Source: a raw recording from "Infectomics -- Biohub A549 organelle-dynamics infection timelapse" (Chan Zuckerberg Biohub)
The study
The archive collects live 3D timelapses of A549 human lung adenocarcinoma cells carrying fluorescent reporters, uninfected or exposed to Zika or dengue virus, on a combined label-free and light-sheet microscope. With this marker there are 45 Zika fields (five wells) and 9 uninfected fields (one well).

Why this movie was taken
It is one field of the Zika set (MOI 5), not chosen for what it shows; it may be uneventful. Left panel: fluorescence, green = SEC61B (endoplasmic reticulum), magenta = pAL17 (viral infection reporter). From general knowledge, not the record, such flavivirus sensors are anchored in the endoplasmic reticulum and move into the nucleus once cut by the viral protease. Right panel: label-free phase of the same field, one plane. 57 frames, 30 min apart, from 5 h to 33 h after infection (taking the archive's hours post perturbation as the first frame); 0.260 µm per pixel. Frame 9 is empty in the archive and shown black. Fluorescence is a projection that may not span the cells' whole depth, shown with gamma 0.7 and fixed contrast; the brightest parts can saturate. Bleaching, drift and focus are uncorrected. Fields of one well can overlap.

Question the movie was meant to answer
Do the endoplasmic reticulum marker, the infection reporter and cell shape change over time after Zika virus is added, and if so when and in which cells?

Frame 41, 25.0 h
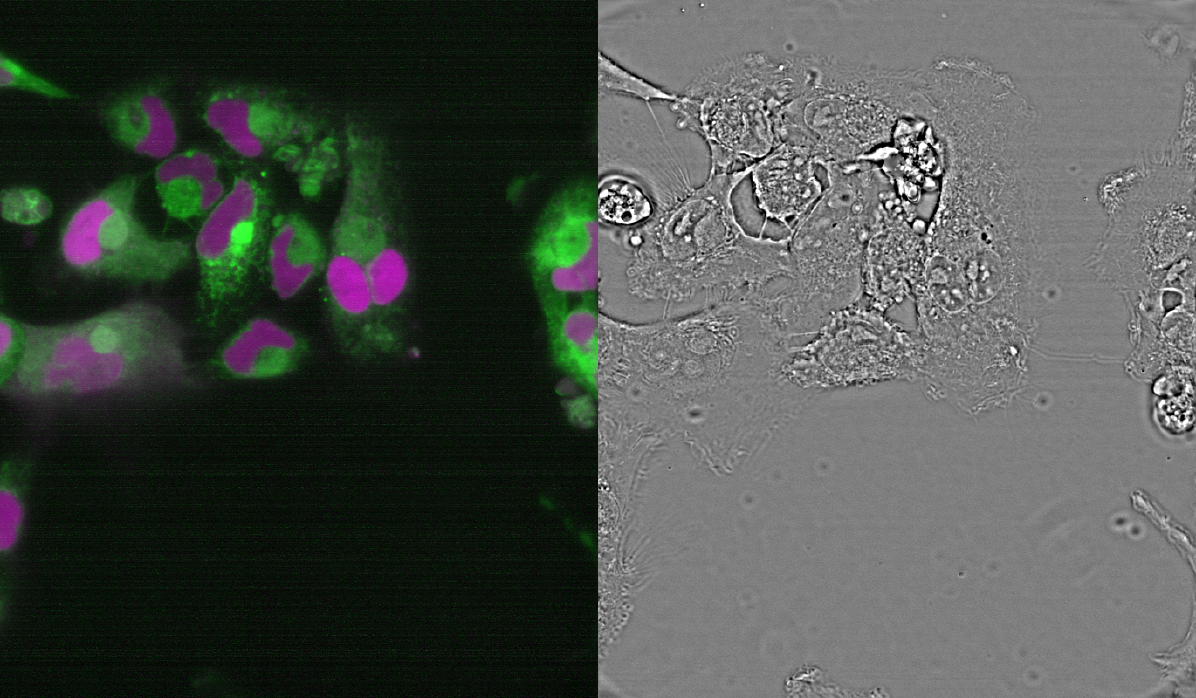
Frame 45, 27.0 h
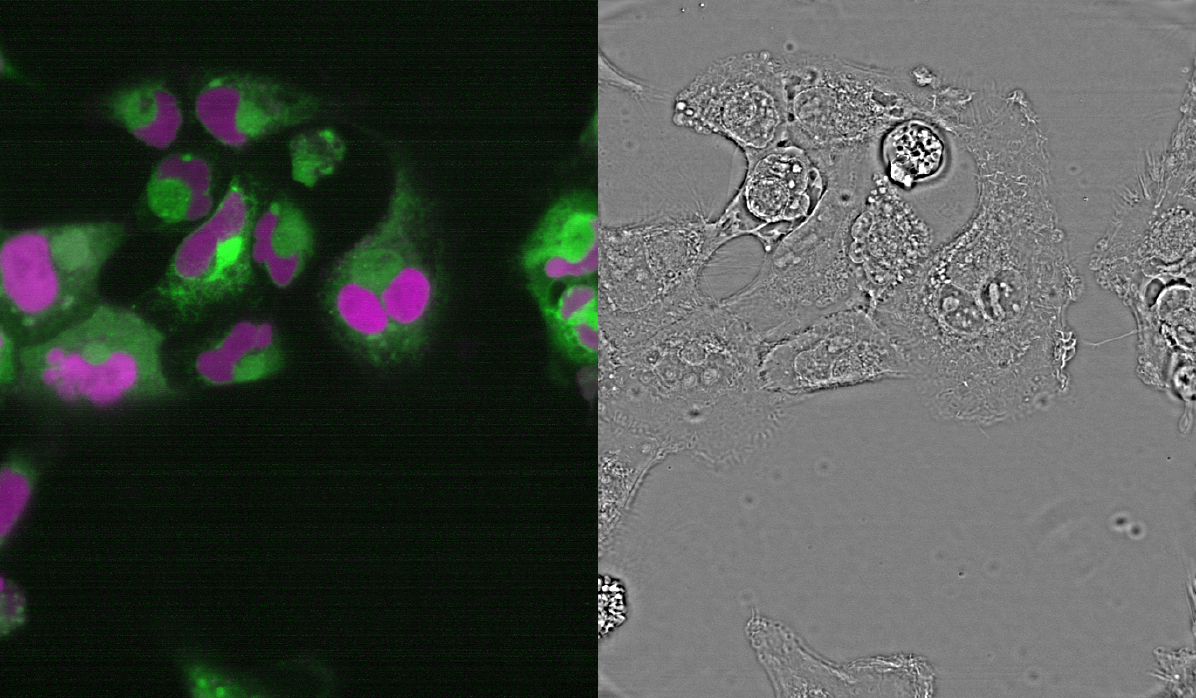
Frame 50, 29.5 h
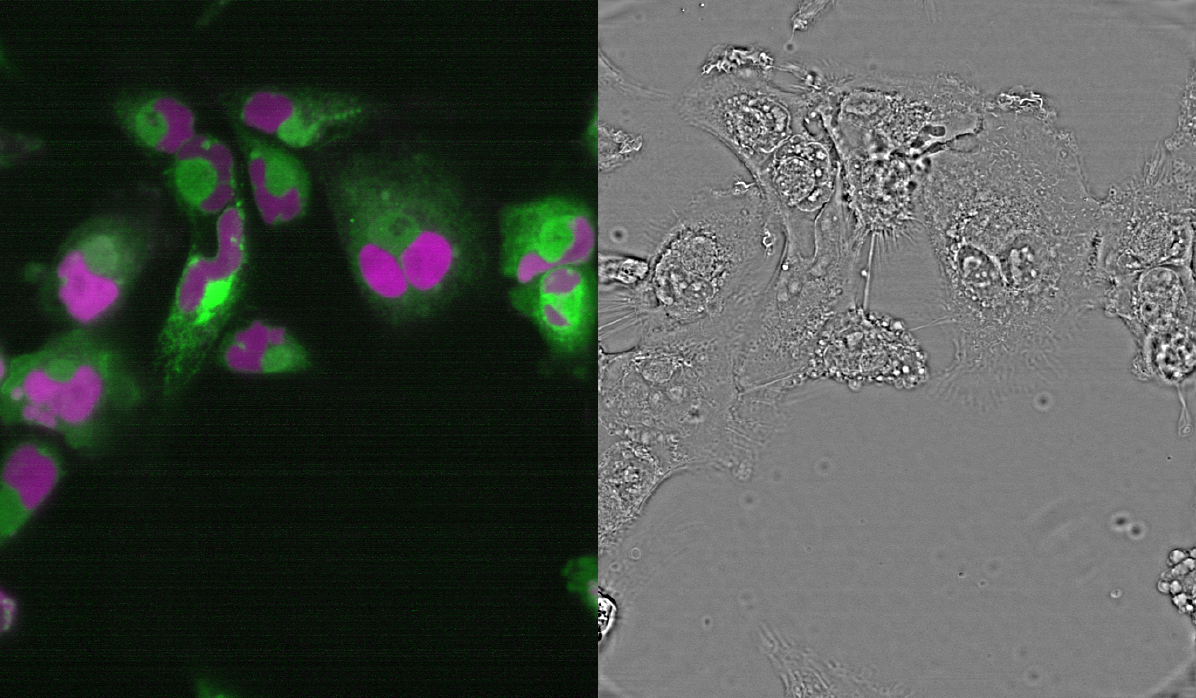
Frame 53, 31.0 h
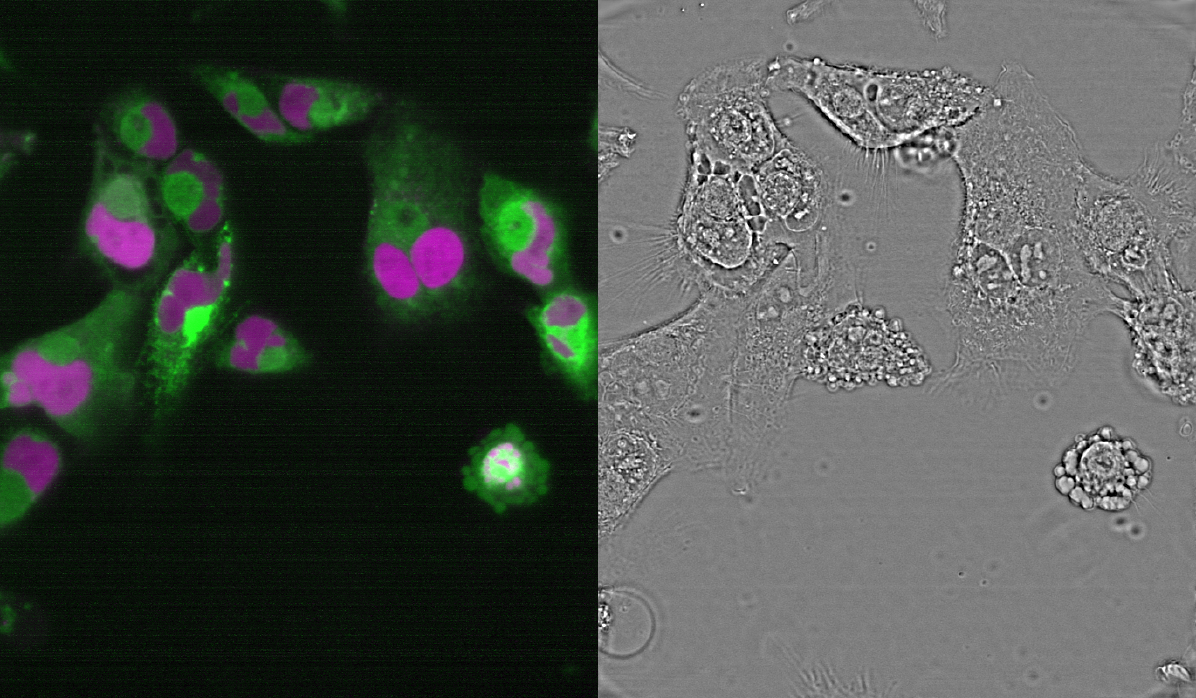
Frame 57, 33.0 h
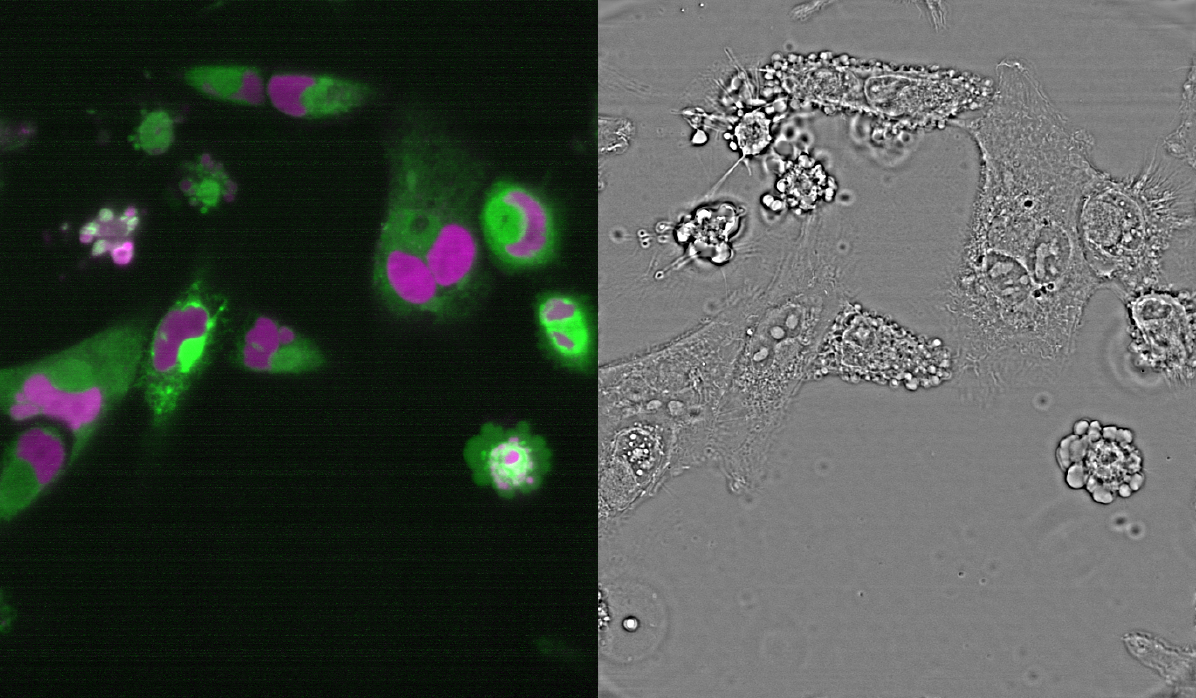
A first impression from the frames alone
Nuclear pAL17 escapes and is recovered within about an hour without mitosis, followed by long-lived nuclear buds. Seen: the nucleus is compact and bright through 24.5 h. At 25 h the cell has spread wide and flat, nuclear pAL17 is about half and the cytoplasm is hazy with reporter. At 25.5 h the nucleus is bright again with several small pAL17-filled buds, some of which stay until 32-33 h. The round ER mass stays intact throughout and the cell never rounds. This nucleus was already lobed at 6.5 h and budded at about 17 h, so it may have been fragile beforehand. Known: interphase envelope ruptures spill soluble nuclear reporter and are resealed. Inference: the rupture coincides with respreading after a contracted phase, so flattening or compression, an ER mass pressing on the nucleus, or a virus-weakened envelope could each contribute. If common, such ruptures would make single-frame scoring of this sensor miss infected cells.

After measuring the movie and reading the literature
Infected cell's nucleus leaks, then refills, without dividing
In one cell of a Zika-exposed lung cancer culture, the infection reporter spilled from the nucleus into the cell body at one time point and was mostly back 30 minutes later without the cell dividing, most likely because the nuclear envelope briefly tore and resealed; whether the virus played any part is untested.

What could not be tested comes first: there is no rupture marker, no 3D stack, and no uninfected cell with a nuclear reporter, so the tear is inferred and viral causation is untested.

One cell at the lower edge of the island held cleaved pAL17 in a lobed nucleus with a round SEC61B-rich mass pressed into it. At 25.0 h nuclear pAL17 fell to 57% of its previous level and the perinuclear cytoplasm rose 1.7-fold; at 25.5 h the nucleus was back to 93-98%. The nuclear/cytoplasmic ratio went 7.2, 2.4, 6.4. The nuclear loss, about 545 units, roughly equals the gain outside, about 563. Other nuclei mostly moved by a few percent and the ER mass was steady.

Some measurements pull the other way. Nuclear signal was already declining before 25 h, the total drifted upwards afterwards, green over the nucleus rose at 25 h, reporter over the ER mass did not rise, and one cytoplasmic patch stayed raised. A change in cell thickness therefore contributed, and because this is a projection that may not span the cell, it remains a rival. It does not explain reporter filling the cell to its edge or the recovery while the cell stayed spread.

The cell did not divide: nucleoli and a nuclear outline persist and it never rounds. Five division-like dispersals found by the same searches look different. Transient rupture with resealing is the best explanation, at about 80%.

The first reader's order needs correction. Lobes or buds existed from 16.5 h and a side tongue at 24.5 h; more small buds appear afterwards and last to 33 h.

In four other Zika movies there was one probable case. In A3 fov8 a bright cell contracted at frame 53, respread with reporter in cytoplasm and blebs at frame 54, and re-concentrated it by frame 57. It saturates at frame 53 and ends two-lobed, so an abnormal mitosis is not excluded. The remaining search hits were judged false, and the raw hit rate was no higher in Zika than in the uninfected movie.

The record has no paper. The nearest paper opened, PMC13761373, already shows blebs forming first, rupturing repeatedly and persisting in uninfected cells. Zika-associated envelope and pore damage is reported in fixed cells (PMC7354628). What is left is one such event in a Zika-exposed A549 cell, seen through its infection reporter. For that one frame a nuclear score would have been lower; how often this happens was not measured.

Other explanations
(1) Focus, thickness or projection artefact, about 8%. For: projection may miss depth, nuclear signal was already falling, and green over the nucleus rose at frame 41. Against: reporter fills the cell out to its edge rather than forming a halo, gain matches loss, neighbours and the SEC61B mass are near flat, and the nucleus recovers while the cell stays spread. (2) Short loss of import or leaky pores without a tear, about 8%. For: flavivirus protease is reported to cleave nucleoporins (PMC7354628). Against: abrupt onset and recovery within an hour; not excluded without a marker. (3) Mitosis or slippage, about 3%. Against: nucleoli and outline persist, no rounding, no daughters. The 5 division-like dispersals found by the same searches look different (B2f5 frame 23, B3f1 frame 29, A4f1 frames 22 and 25, A3f8 frame 25). (4) Fresh cleavage of ER-bound reporter flooding the cytoplasm, about 1%: would not lower nuclear pAL17.

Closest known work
Nearest: PMC13761373 (opened, passages read). NLS-GFP time-lapse in mouse fibroblasts and HT1080; blebs mostly form before rupture, cause repeated ruptures and are long-lived. Same: nuclear reporter leak, deformation first, persistent buds. Differs: uninfected, other cells. Left as new: only that one such event is seen in a Zika-exposed A549 cell through a protease-released reporter. PMC12669966 (opened, passages read): NLS-GFP at 2-min intervals scores bleb ruptures, lamin B1 as marker; uninfected. PMC7354628 (opened, passages read): Zika and dengue alter the envelope by EM and nucleoporins in Huh-7, and it cites extrusion sites and kidney-shaped nuclei; no live leak and refill in the passages read. PMC9640912 (opened, passages read): FlavER, a protease-released ER-to-nucleus reporter live in dengue; no nuclear leak in the passages returned. Abstracts only, not opened: PMC10754076, PMC5527285, PMC12583611. Our searches returned no live transient rupture in flavivirus-infected cells; that is a limited search.

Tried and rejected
A first search for nuclei losing over 28% signal recovered the target; after excluding the main movie's frame 29 (its fluorescence is black in this file) and non-recovering cases, 52 hits remained, 48 of them displayed: mostly cells moving away, deaths and divisions. A second search on nuclear/cytoplasmic ratio gave no output and was rerun: 49 hits in 4829 tracked triplets in five Zika movies, 11 in 758 in the uninfected movie. All 60 were displayed; 1 was the target, 1 the probable A3f8 case, the rest were judged by eye to be motion, edges, mitosis or death. The raw hit rate is not higher in Zika (1.0% against 1.5%), so the detector is mostly false positives and supports no rate or infection effect. The searches miss fast cells and ruptures shorter than 30 min. B4f1 frame 41 was checked closely: a moving intact nucleus. Cytoplasm-right values after frame 43 and the segmentation at frame 48 are contaminated by neighbours and not used.

